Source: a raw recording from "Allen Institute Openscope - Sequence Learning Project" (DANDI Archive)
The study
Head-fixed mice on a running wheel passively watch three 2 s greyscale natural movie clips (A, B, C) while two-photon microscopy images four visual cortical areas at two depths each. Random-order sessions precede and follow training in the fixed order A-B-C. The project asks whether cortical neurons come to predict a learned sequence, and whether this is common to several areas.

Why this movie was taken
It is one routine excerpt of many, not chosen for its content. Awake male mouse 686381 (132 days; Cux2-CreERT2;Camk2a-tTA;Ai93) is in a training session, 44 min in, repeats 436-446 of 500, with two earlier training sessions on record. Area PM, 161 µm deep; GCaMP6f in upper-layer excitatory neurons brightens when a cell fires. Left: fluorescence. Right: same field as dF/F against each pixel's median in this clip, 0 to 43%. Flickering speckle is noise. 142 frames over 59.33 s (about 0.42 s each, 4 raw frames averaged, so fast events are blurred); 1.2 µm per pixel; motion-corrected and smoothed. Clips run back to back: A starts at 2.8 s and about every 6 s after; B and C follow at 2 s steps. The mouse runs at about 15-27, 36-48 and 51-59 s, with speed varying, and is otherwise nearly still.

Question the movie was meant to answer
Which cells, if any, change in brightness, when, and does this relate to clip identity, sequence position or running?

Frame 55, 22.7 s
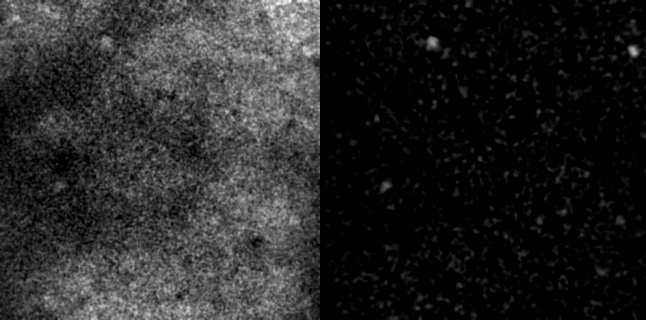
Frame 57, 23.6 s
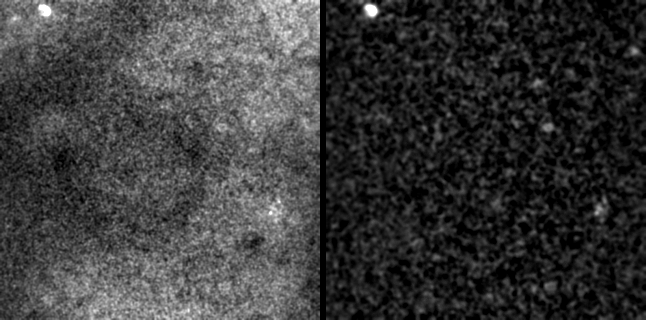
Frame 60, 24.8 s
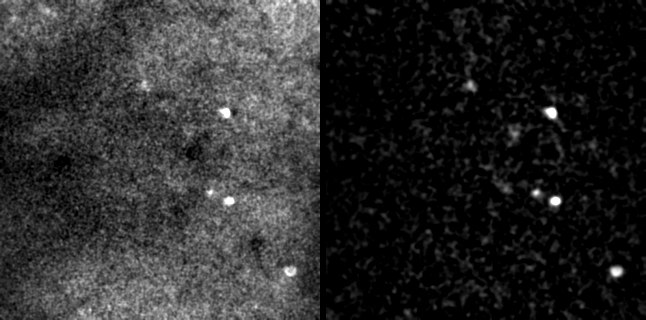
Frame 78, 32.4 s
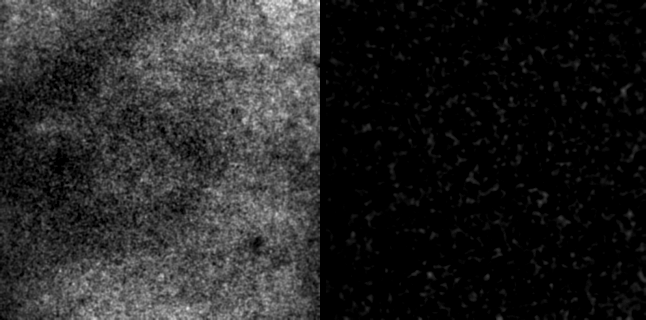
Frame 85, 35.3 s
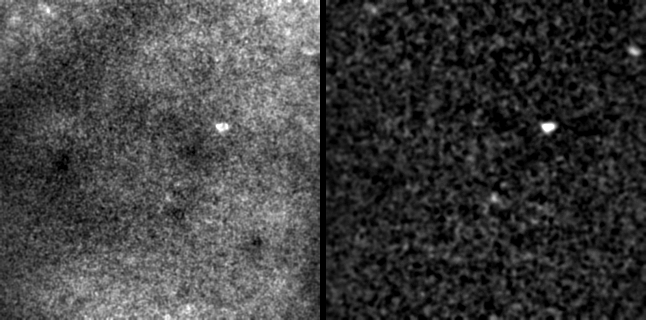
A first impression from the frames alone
A-to-B cells glow before or at B onset, possibly an anticipatory shift. Seen: the edge cell is visible at 22.7 and 46.7 s, each about 0.1 s before stated B onset, and has fired around this switch in all ten cycles. The summary reports that, in this mouse's pre-training random-order recording, the partner fired about 0.3-1.0 s after B onset, against mostly within 0.6 s here, while other B cells kept their timing. Inference: late-A content could drive the early start, but a shift confined to this pair would be what learned expectation of B predicts. Averaging over 0.4 s and uncertain cross-day identity keep confidence low.

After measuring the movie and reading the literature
Cell glows near clip switch, prediction unproven
A mouse visual-cortex cell fired at every switch from clip A to clip B and seemed to start slightly early in 3 of 10 repeats, but before training it also tended to respond around the end of A when B did not follow, so learned expectation of B is neither shown nor ruled out.

First, what could not be tested: whether B is expected. That needs unaveraged traces, exact frame times, the random block after training, and omissions. One test ran and came out against my own first reading: before training, no A-to-nonB switch of nine shows edge-cell signal in a bin ending before the switch.

What is seen: two PM cells fire at ten of ten A-to-B switches here and ten of ten in an earlier training session. The edge cell sometimes seems to begin before B: 3 of 10 cycles (2 of 10 on the left panel) if frame stamps mark bin centres, 0 of 9 if they mark bin starts. Stray screen light hints at centres but does not settle it. The frames first cited, at about -0.1 s, pool 0.42 s and include time after onset. Averaging could therefore have produced much of the finding, and perhaps all. The partner is early in 0 of 10 cycles; on day 123 the edge cell is early in 0 of 10.

Does the edge cell need B? Before training, with random order, the registered site responds near 3 of 4 A-to-C/grey switches against 1 of 8 when A did not precede (p=0.004; left panel p=0.009), and weakly at A-to-A (1 of 5 against 0 of 5; p=0.011). It also responds at 3 of 5 nonA-to-B switches. So a response tied to A without B exists in the naive animal, but its timing relative to the boundary is unresolved, A-to-A is weaker than expected of simple end-of-A drive (p=0.013), and on the left panel none of the four A-to-C/grey peaks passes 3 SD. The signals are faint and identity rests on registration across 14 um of depth. Visual drive by the end of A and the start of B remains the simplest account (about 55%, inferred); expectation is not excluded (about 15%).

The partner's advance (+0.35, +0.11, -0.01 s on days 118, 123, 132) is real in these traces but not special: five of six other sites advance by at least 0.2 s, and 14 of 20 by template lag, with two unchanged and four later. Running, context, depth and a poorly checked day-118 clock differ between sessions.

Nearest paper opened is PMC10849505: V1 responses move towards stimulus onset after passive sequence training, and pre-sequence ramps exist at baseline. PMC13496207 finds anticipatory-looking ramps in naive PM; PMC8397750 finds stable timing for movie episodes. No paper on this dataset was found. What is left is a single-mouse lead.

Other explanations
1. Learned expectation of B, about 15%. For: pre-onset edge signal only on day 132 (3 of 10, against 0 of 10 and 0 of 9). Against: depends on bin-centre stamps; partner 0 of 10; A-dependent response without B before training. Decisive tests cannot be run here.
2. Frame averaging or stamp convention accounts for all apparent early firing, about 25%. Explains the frames at -0.1 s; with start stamps 0 of 9 cycles are early. Harder for 51 at -0.41 s.
3. Gain: edge peaks are larger on day 132 (left panel 95 against 56 and 20), so a faint early foot is easier to see. Not excluded.
4. Running: day 118 all running, day 123 nearly still, main mixed. Of the three early cycles, one has speed 2, one 37 cm/s, and the last 14 (3 s means). Centroids alike still and running. Cross-day role not excluded.
5. Clock offset for the cross-day advance: light lag 0 for day 123; day 118 check weak (CI -0.05 to 0.10, stray light nearly absent). Non-uniform lags argue against a pure offset.
6. Adaptation, context or drift: not separable.

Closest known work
Nearest: PMC10849505 (opened by passages): passive ABCD training, mouse V1 layer 2/3. Same: responses move towards stimulus onset after training; pre-sequence ramps exist at baseline. Differs: V1, other stimuli, grey gaps between sequences. Left as new: natural clips back to back, in PM, single matched sites in one mouse.
PMC13496207 (opened by passages): PM and PPC, passive; apparently anticipatory ramps occur in naive mice with random timing. Differs: grey intervals between brief audiovisual stimuli.
PMC8397750 (opened by passages): V1 movie episodes stable in time, unstable in gain, over weeks. Differs: several sites here advance.
PMC8397766 and PMC7043888: seen in search only.

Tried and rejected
My first conclusion, that late-A firing before training refutes expectation: withdrawn, since bins ending before onset are 0 of 9 and the earlier figure of 17.5 (3 bins) came from bins straddling the switch. Start versus centre stamps by stray-light fit: undecided. ROI at the brightest day-118 pixel nearby (275,39), 6 px off: not used; shifted ROIs kept the A effect (p=0.0014 to 0.0054). Sites with template R2 below 0.25: no lag taken. Day-118 null of 150 random positions: edge score in the top 0.7%, one position scored higher.

